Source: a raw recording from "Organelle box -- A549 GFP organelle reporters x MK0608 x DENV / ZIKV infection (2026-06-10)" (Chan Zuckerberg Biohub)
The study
Live A549 human lung adenocarcinoma cells carrying one GFP organelle marker and one mCherry virus reporter are filmed with or without dengue or Zika virus, and with MK-0608 (an inhibitor of viral genome replication) or its solvent DMSO.

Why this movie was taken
It is one of 16 fields of Zika-infected, DMSO-treated cells (well C5) with this marker, in a collection comparing infection and drug arms; it was not chosen for what it shows. Top left: GFP-TOMM20 (mitochondrial outer membrane), maximum projection that may miss part of the cell depth. Top right: label-free phase, one plane. Bottom left: mCherry pAL17, a Zika translocation sensor; from general knowledge, such sensors are anchored in the endoplasmic reticulum and enter the nucleus when cut by the viral protease. Bottom right: merge, GFP green, mCherry magenta. Spinning-disk confocal, 0.352 µm per pixel, gamma 0.7, fixed contrast; bright parts can saturate. Four frames at 0, 6, 12 and 18 h after the first; filming began a few hours after virus addition, exact time and dose not given. No bleaching, drift or focus correction; cells may move, divide or detach unseen between frames.

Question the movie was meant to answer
Do the sensor's distribution, the mitochondria and the cells' appearance change over 18 h in this infected, vehicle-treated well, and if so, how?

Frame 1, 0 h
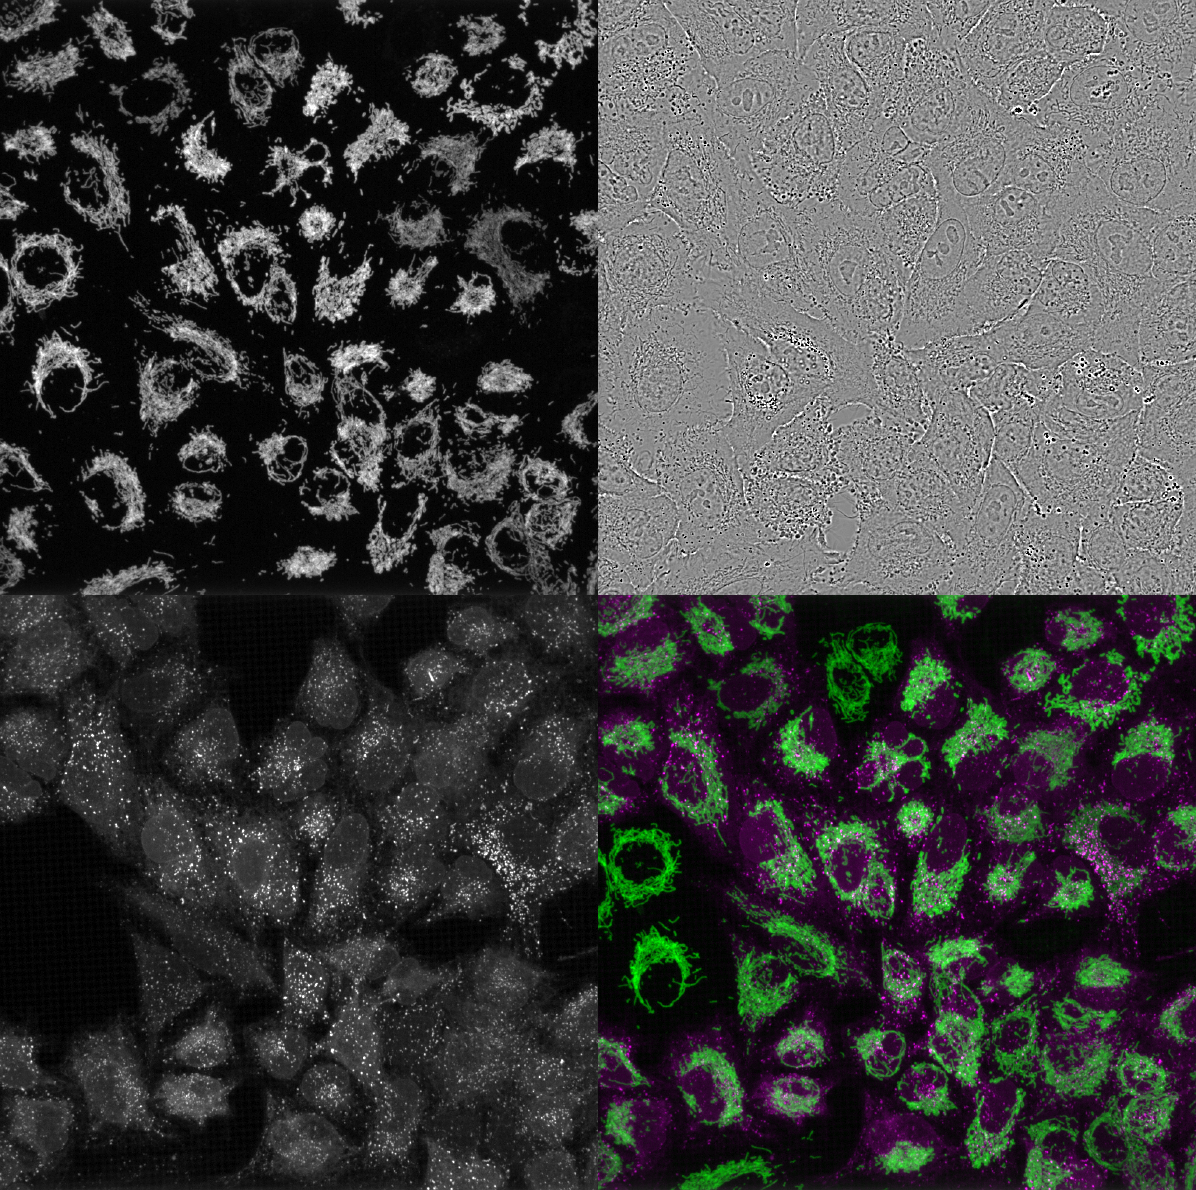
These A549 cells are the Zika host. The virus enters, its RNA is translated at the endoplasmic reticulum (ER), and the polyprotein is cut by host proteases and by the viral protease NS2B-NS3 on the ER's cytosolic face, where replication compartments then form. In sensors of this kind, the same protease frees the fluorescent protein from its ER anchor so that it can enter the nucleus (shown for a related dengue reporter, PMC12336820), so rising nuclear signal should report viral protein production. With only DMSO present, replication is not drug-blocked, and the film asks whether sensor, mitochondria and cell health change together.

At this point the cells form a nearly confluent, flat and well-spread layer, with intact nuclei, clear nucleoli and few gaps; most nuclei are oval, though a few are already notched or lobed, as some are in uninfected cells. Their mitochondria are mostly tubular networks gathered around or to one side of the nucleus, though some cells hold shorter pieces or compact clumps. Reporter level varies: a few cells with clear TOMM20 signal show almost no mCherry and cannot report infection. Elsewhere the sensor is diffuse with many cytoplasmic puncta, probably lysosomes or aggregates, as mCherry resists degradation. Several nuclei already carry a faint, even signal, without standing out strongly. Uninfected cells with this sensor show the same, so it is mostly baseline (leakage or out-of-focus cytoplasm), and infection cannot yet be assigned cell by cell.

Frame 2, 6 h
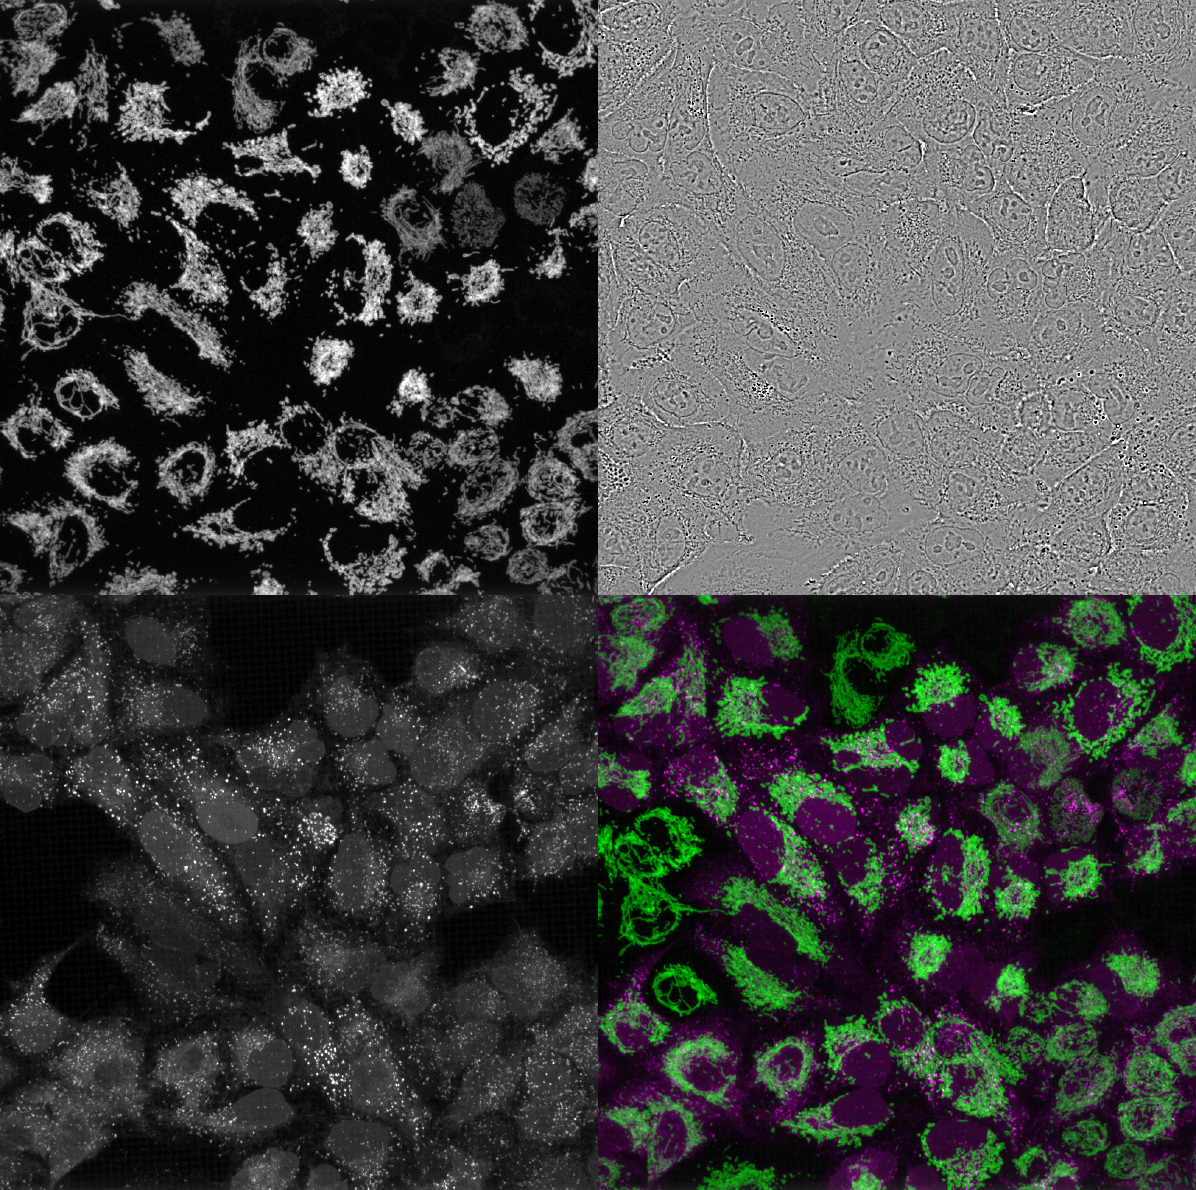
The infected layer has barely begun to report protease activity. A pair of neighbouring cells left of centre now has smooth, evenly filled nuclei above the surrounding cytoplasm, the best candidates for early NS2B-NS3 cleavage, and a few near the lower edge look weakly similar. Across the field, however, nuclear signal has not risen beyond the baseline seen at 0 h or in uninfected cells, so these nuclei remain tentative. Cytoplasmic puncta persist, so they do not track cleavage.

The clearer change is in cell architecture. Several more nuclei are now notched or multilobed, often with mitochondria and sensor puncta collected in the hollow, so this deformation appears before strong nuclear mCherry. Mitochondria in some reporter-positive cells are slightly shorter, with separate rods and grains at the network edges; the connected pieces have shortened by only about a tenth on average and are not measurably thicker. This may be early fission or reduced fusion, from infection or from stress. Several reporter-poor cells at one side keep long, thin tubules, but they had such tubules at 0 h and their infection status is unknown.

Cells still divide: where one cell with weak TOMM20 lay at 0 h, two rounded neighbours with similarly weak TOMM20 now sit side by side, probably new daughters. The rest of the layer stays flat and spread, without widespread death.

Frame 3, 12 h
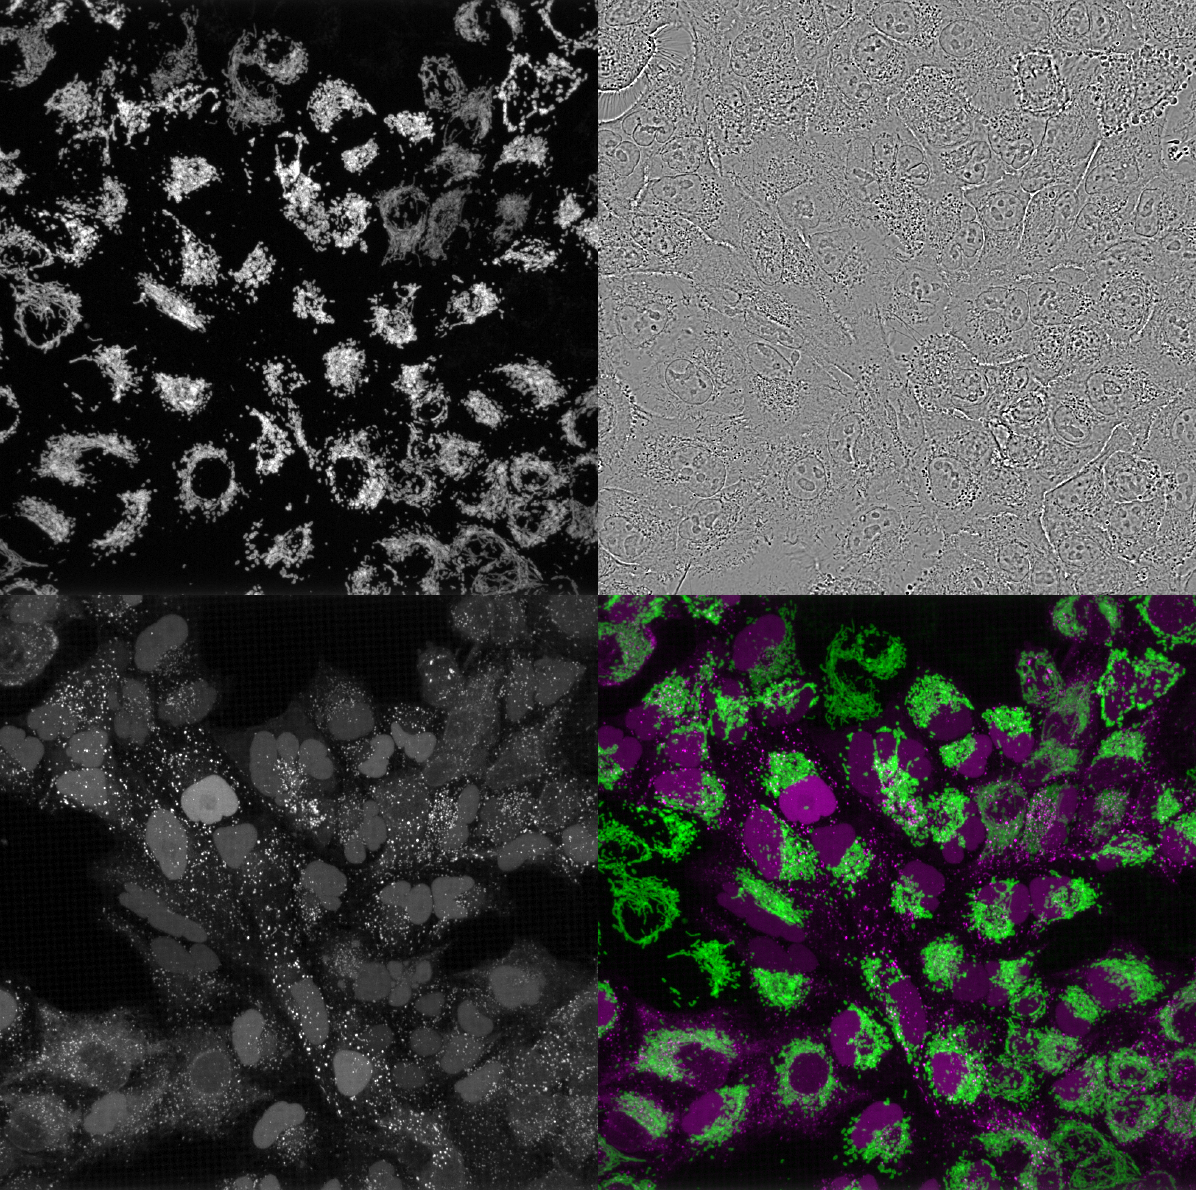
The protease sensor now reports much more cleavage, so viral protein production has probably spread through many reporter-positive cells. Nuclei at least twice as bright as their surrounding cytoplasm have risen about fourfold since 6 h, a few are very strong, and the diffuse cytoplasmic mCherry has dimmed by roughly a seventh. That redistribution argues against simple leakage, and uninfected cells show no such rise at the same time. A few cells, such as one near the lower left, still have a nucleus darker than their cytoplasm, so the response is not synchronous.

Lobed and kidney-shaped nuclei, present in several cells at 6 h, are now common among sensor-positive cells, with mitochondria packed beside them or in the hollow. In other Zika-infected cells, ER replication factories are surrounded by drastically reorganised microtubules and intermediate filaments (PMC7381349); such structures may press on the nucleus here, though neither ER nor cytoskeleton is labelled. Mitochondria in these cells are mostly short rods and grains, and average piece length has fallen again, whereas several cells without nuclear sensor or with little reporter keep long tubules. Uninfected cells show no comparable shortening, which links fragmentation to infection without proving it; other Zika-infected cells fragment their mitochondria too (PMC7381349, PMC7785723).

Most cells remain spread. A large cell at the upper left has rounded up but stays tethered by long retraction fibres, without shrinking or nuclear sensor, so it is probably in mitosis. A few others near the top have granular, refractile margins, suggesting early stress.

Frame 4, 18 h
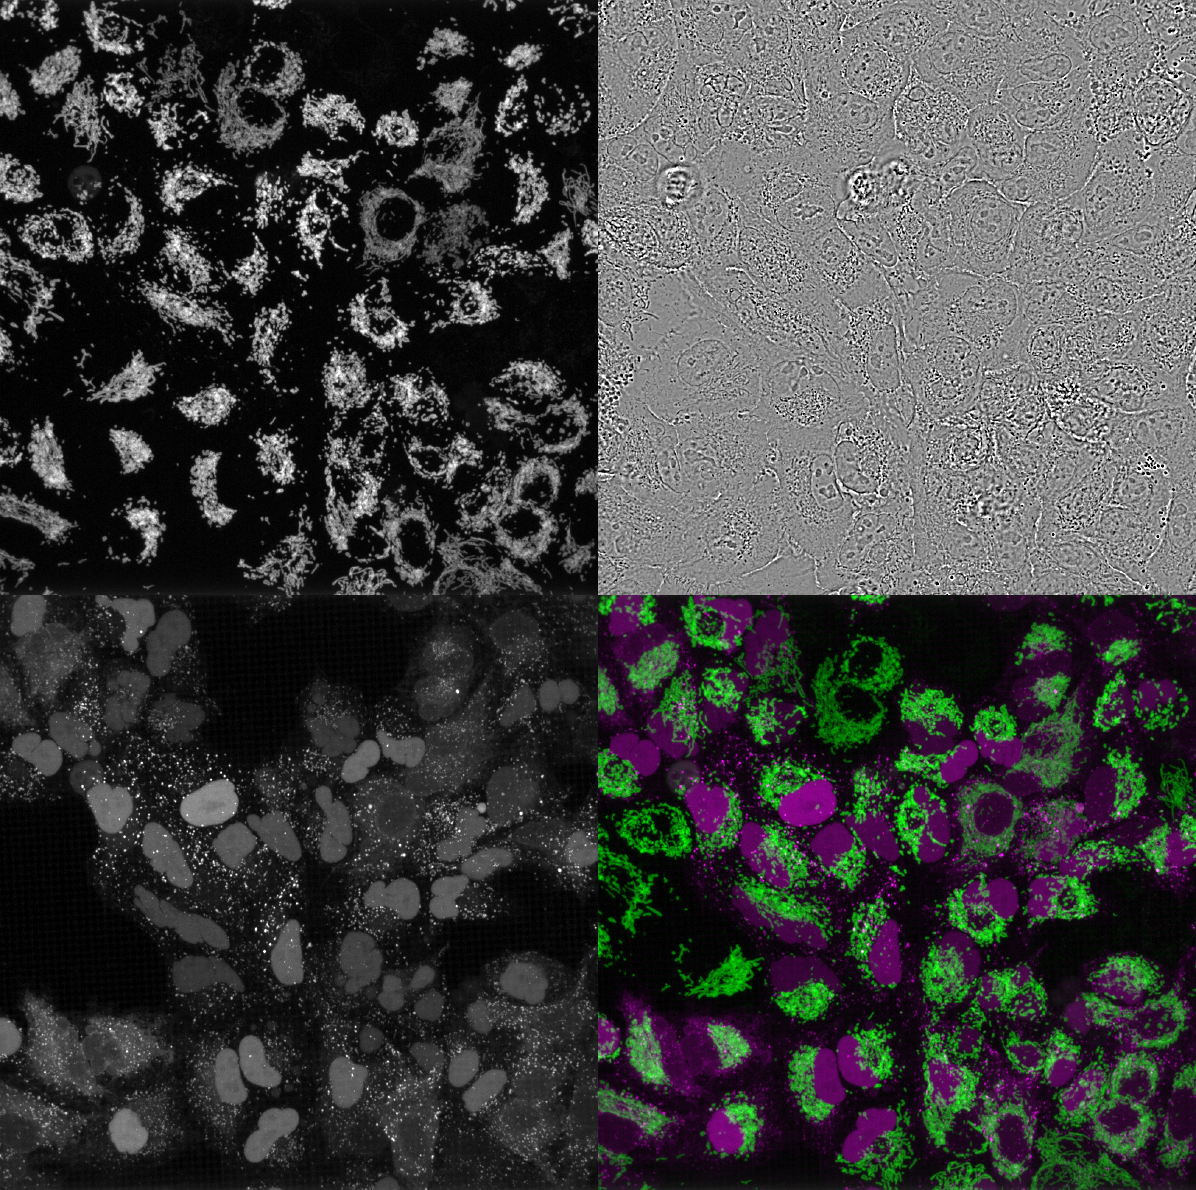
The protease response is still building, with no sign of a plateau. Nuclei at least twice as bright as their cytoplasm have nearly doubled in number again since 12 h, a gain as large as in the previous interval; more stand out in the lower part, and diffuse cytoplasmic mCherry has dropped by roughly another third. Viral protease therefore probably continues to cut the ER-anchored pool in cells already responding and in newly responding ones, since mCherry that has entered the nucleus can also simply accumulate. A few cells at lower left and upper right still show no nuclear enrichment.

Sensor-positive cells keep indented nuclei and crescents of short mitochondria; average piece length is no lower than at 12 h, so fragmentation has levelled off while sensor cleavage goes on. One dim-TOMM20 cell without nuclear enrichment keeps thin tubules, supporting the link to infection. However, some reporter-poor cells also have shorter mitochondria, so unseen infection or local stress remains possible.

The cell that had rounded at upper left is replaced by a spread cell with cytoplasmic sensor, which fits completed mitosis and not death. Elsewhere a first cell is probably dying: it is round, refractile and only about 12 µm across, with diffuse TOMM20, a few clumps, and weak diffuse mCherry. A second refractile, blebbed cluster lies nearby and is probably dying as well, and the lower right has become more granular, but most cells remain spread, so infection here advances well ahead of widespread death.

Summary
Zika virus makes its proteins at the ER of these A549 cells, where the viral protease NS2B-NS3 cuts the polyprotein. The same protease is expected to free mCherry from its ER anchor and let it enter the nucleus. At 0 h the sensor was mostly diffuse and punctate in the cytoplasm, with the faint nuclear signal that uninfected cells also show, and many mitochondria formed tubular networks. By 6 h only a pair of cells stood out as tentative early responders, but several more nuclei had become notched or lobed and mitochondria in some cells were slightly shorter. By 12 h many nuclei stood out strongly while diffuse cytoplasmic mCherry dimmed, so protease activity had probably spread through many reporter-positive cells; lobed nuclei with crescents of short mitochondria were common. By 18 h strongly enriched nuclei had nearly doubled again and cytoplasmic mCherry had dropped further, with a few cells still unresponsive. Cells probably divided around 6 and 12 h. At 18 h one small, refractile cell with diffuse TOMM20 and a nearby refractile cluster were probably dying, but most of the layer remained spread.

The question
The movie answers the question largely yes. The sensor's change is clear: mCherry moves from cytoplasm to nucleus in many reporter-positive cells, hardly at 6 h, strongly at 12 h and still increasing at 18 h. Mitochondria shorten slightly by 6 h and clearly by 12 h, clustering beside the nucleus, then level off. Nuclei become lobed from 6 h, and probable death is limited to a few cells at 18 h. This field alone cannot show cause, but companion fields help: another field of this well repeats the sensor and mitochondrial changes, two uninfected DMSO fields show neither, and a Zika-infected MK-0608 field shows nuclear sensor mainly at 18 h, with milder shortening. That ties the changes to infection and suggests that the drug delays sensor cleavage without abolishing it, though fields of one well are not independent replicates. Six-hour gaps also prevent reliable tracking of most cells and the exact order of events.

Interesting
1. Many nuclei become lobed or kidney-shaped, with mitochondria in the hollow, and this begins at 6 h, before strong nuclear sensor. Viral ER factories or a reorganised cytoskeleton may press on the nucleus. The increase is clear, but some uninfected cells have lobed nuclei too, and the cause is a guess. Filming labelled ER, microtubules and nuclear envelope, with and without MK-0608, would test it.

2. A few reporter-positive cells, at lower left and upper right, lack nuclear enrichment even at 18 h. They may be uninfected, infected late or restricting the virus through interferon signalling. Their presence is fairly certain, the reason unknown. Staining for viral RNA, NS3 and an interferon-response protein after filming, then repeating with JAK inhibition, would separate these.

3. Some reporter-poor cells at the left edge also have shorter mitochondria by 12 to 18 h, while a neighbour keeps long tubules. They may be infected unseen, or be responding to infected neighbours; light or crowding alone is less likely, because uninfected fields filmed at the same intervals show no overall shortening. I am moderately sure of the change, given the sparse sampling. Viral antigen staining and conditioned medium cleared of virus would distinguish these.

